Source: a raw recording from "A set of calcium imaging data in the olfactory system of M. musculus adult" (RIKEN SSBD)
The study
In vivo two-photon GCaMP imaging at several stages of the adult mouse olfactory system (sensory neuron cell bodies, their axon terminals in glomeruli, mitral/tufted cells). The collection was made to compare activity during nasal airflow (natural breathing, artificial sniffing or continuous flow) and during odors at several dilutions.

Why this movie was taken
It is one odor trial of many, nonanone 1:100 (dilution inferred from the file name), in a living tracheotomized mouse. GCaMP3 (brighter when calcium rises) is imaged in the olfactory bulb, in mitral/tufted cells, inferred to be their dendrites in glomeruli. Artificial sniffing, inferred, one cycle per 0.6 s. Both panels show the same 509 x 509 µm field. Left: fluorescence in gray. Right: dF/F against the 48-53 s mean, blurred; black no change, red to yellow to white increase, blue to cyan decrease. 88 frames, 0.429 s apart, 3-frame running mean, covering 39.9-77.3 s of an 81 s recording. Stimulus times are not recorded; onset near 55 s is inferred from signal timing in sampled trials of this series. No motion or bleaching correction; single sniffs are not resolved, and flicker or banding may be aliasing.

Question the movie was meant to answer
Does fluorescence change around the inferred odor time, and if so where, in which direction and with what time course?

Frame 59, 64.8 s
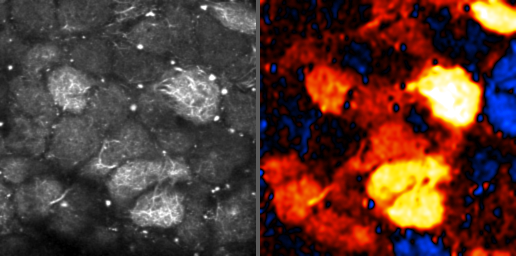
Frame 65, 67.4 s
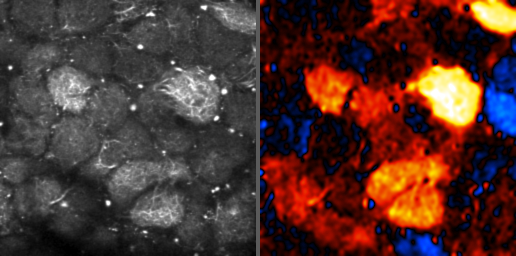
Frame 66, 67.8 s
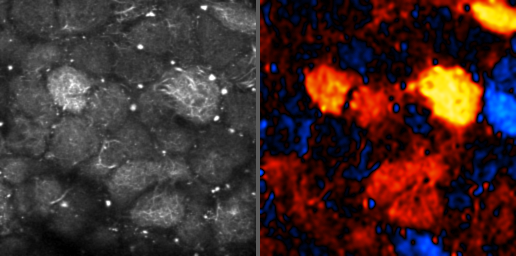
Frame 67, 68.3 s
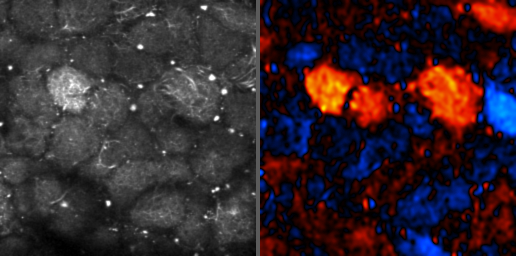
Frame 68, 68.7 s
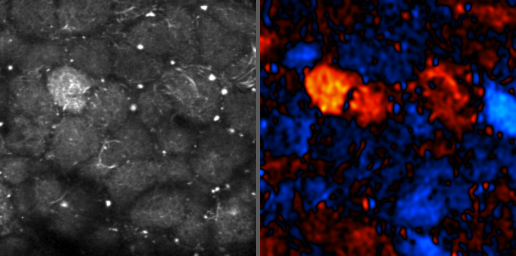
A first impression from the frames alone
An excited channel switches to suppression that deepens as odor ends and outlasts the neighbour's excitation by about 9 s. Seen: the territory is clearly raised from 55.4 to 60.5 s, near zero at about 62 s and clearly negative at 64.4 s. It is even lower at 67.8-70.9 s, when the fibre-rich neighbour has already collapsed, and only slightly shallower at 77.3 s. Inference: if inhibition driven directly by the neighbour were the cause, the decrease should shrink when the neighbour falls, but it grows. Loss of tonic airflow drive through adapted receptors, or slow inhibition or afterhyperpolarisation within the channel, fits better. The notes report the switch in repeats, but do not stress that the minimum comes after offset.

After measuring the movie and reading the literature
Odor-excited glomerulus goes dark and loses its rhythm
In all three repeats of one odor in one mouse, one unit of the olfactory bulb first brightens, then dims during the odor to below its starting level, and stays dim with almost no trace of its usual rhythm, which probably follows the artificial sniffs, until the movie ends about 9 seconds after its neighbor has switched off.

The tests that would settle the cause cannot be run here: no sensory terminals, no airflow-off trial, no blockers, no other odor. What follows is one odor in one field of one mouse, three trials.

A glomerulus gathers input from one receptor type. The one at the right margin roughly doubles its brightness when the odor arrives, fades while its neighbours are still excited, crosses its starting level at about 62-63 s and settles 43-46% below it. This happened in 3 of 3 trials. The first reader's observation stands, with corrections. The fall takes no consistent extra step when odor ends; it flattens, as if reaching a floor. Nine seconds is a lower bound, because the movie stops with the glomerulus still dark. And it is not alone: a glomerulus at the bottom edge also switched from strong excitation to suppression in 3 of 3 trials.

It is not an imaging fault. Unclipped bright spots stay within 3%, a one-pixel shift changes the signal by 0.2%, all parts fall together, and the glomerulus above returns to baseline in the same frames. The three-frame averaging blurs timing but cannot make a 43% fall.

What was lost? Sniffs every 0.6 s, if that inferred period is right, should appear in this slow scan as a rhythm at 0.664 Hz. The glomerulus has one, about 3% of its brightness before odor; afterwards amplitude drops from 1.94, 1.93 and 1.94 to 0.09, 0.20 and 0.09, while the glomerulus above keeps its own. Of 20 rhythmic patches, only this one kept 12% or less in every trial. But the loss is not a second, independent finding. Rhythm size follows brightness above about 35 units almost in proportion (r 0.98-0.99, overlapping windows), and the final level is 36-38. The simplest reading is that most of its resting signal was this modulated activity and that it was turned off. An indicator limit at low calcium could look similar.

The rule does not extend to the field. Other rhythmic patches keep or gain rhythm, and in the main trial one lost rhythm while brighter than baseline.

The cause is inferred: sensory adaptation that also blunts airflow drive, about 45%, or slow circuit inhibition, about 35%. Against adaptation, neighbours given the same odor hold their response, and published suppression vanishes with glutamate blockers.

The nearest opened paper, PMC8059884, reports biphasic glomerular responses and suppression with reduced glutamate, for short odors. The long persistence, with rhythm falling in step, was not found in the passages read. The likely source paper was not readable and may plot it.

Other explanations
1. Slow inhibition in the glomerular circuit, about 35%. For: U is suppressed during odor and its rhythm falls to 0.4-0.6 while suppressed; L undershoots about 0.2. Against: U recovers at offset, T does not. Persistence after the neighbour's fall does not exclude it; a slow or floored response would look the same, so the first reader's argument is weaker than stated.
2. Afterhyperpolarisation or intrinsic fatigue, about 13%. Against: N reaches +2.1 to +2.6 but undershoots only 0.05-0.2, and T falls while odor is on.
3. Receptor antagonism by lingering odor, about 5%. Not testable.
4. Artefact, under 2%. Drift, focus, bleaching, edge and display do not fit (see observation). Processing: the 3-frame mean blurs times by about a second and weakens the rhythm; it cannot make a 43% fall. Baseline division could exaggerate percent, but raw brightness falls 62 -> 36. The movie excerpt hides recovery after 77.3 s.
5. Indicator floor as the source of the lost rhythm: not excluded, since rhythm size follows brightness. It cannot make the fall itself.

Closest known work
Nearest: PMC8059884 (opened, passages read). MT tuft glutamate and calcium imaging; biphasic glutamate responses in 3.5% of glomerulus-odor pairs; MT suppression often with glutamate below baseline, OSN adaptation named as one possible cause. Same: excitation and suppression in one glomerulus. Left as new: suppression that outlasts odor by 9 s or more, with the rhythm falling in step with brightness while an adjacent glomerulus keeps its own. Not found in the passages read.
PMC4585128 (opened): 30 s odor lowers later responses for minutes, attributed to OSN adaptation; test pulses, not ongoing activity.
PMC4219419 (opened): 15 s odors; tufted cells adapt, no off-responses in almost 1000 pairs; some mitral off-responses. Cell bodies.
PMC8578712 (opened): MT suppression persists after GABA-B block and vanishes with APV+NBQX. Supports the inhibition rival or multisynaptic drive.
PMC7198493 (opened): OMP-knockout ORNs are silenced by repeated odor or puffs; heterozygotes keep firing. Mutant precedent only.
PMC3610170, PMC11908152, PMC8369031 (opened): related dynamics, not this time course in the passages read.

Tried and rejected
- Rhythm loss as separate evidence from dimming: rejected; the two are nearly proportional in T.
- 'Only T switches': rejected; the bottom-edge glomerulus does so in 3 of 3 trials, with too weak a rhythm to judge (0.18-0.45 pre, 0.07-0.17 post). Tile scan also flagged a tile at x 84, y 44 in 2 of 3 trials and one at x 144, y 244 in 1 of 3.
- 'Rhythm loss always means dimming': rejected. In the main trial one patch (x 33, y 98) keeps 6% of its rhythm at only -0.10, and one (x 69, y 90) keeps 33% while brighter than baseline (+0.22); neither repeats.
- 'Rhythmic patches generally go dark': rejected. Top tiles change by a median -0.04, -0.01, -0.06; several patches keep or gain rhythm.
- 'Stronger excitation gives deeper undershoot': rho -0.24, -0.11, -0.06, weak or absent.
- Single exponential decline: predicts -0.60 to -0.72 at 70 s, observed -0.43 to -0.46.
- Copied trials: T baselines correlate -0.54 to 0.47.

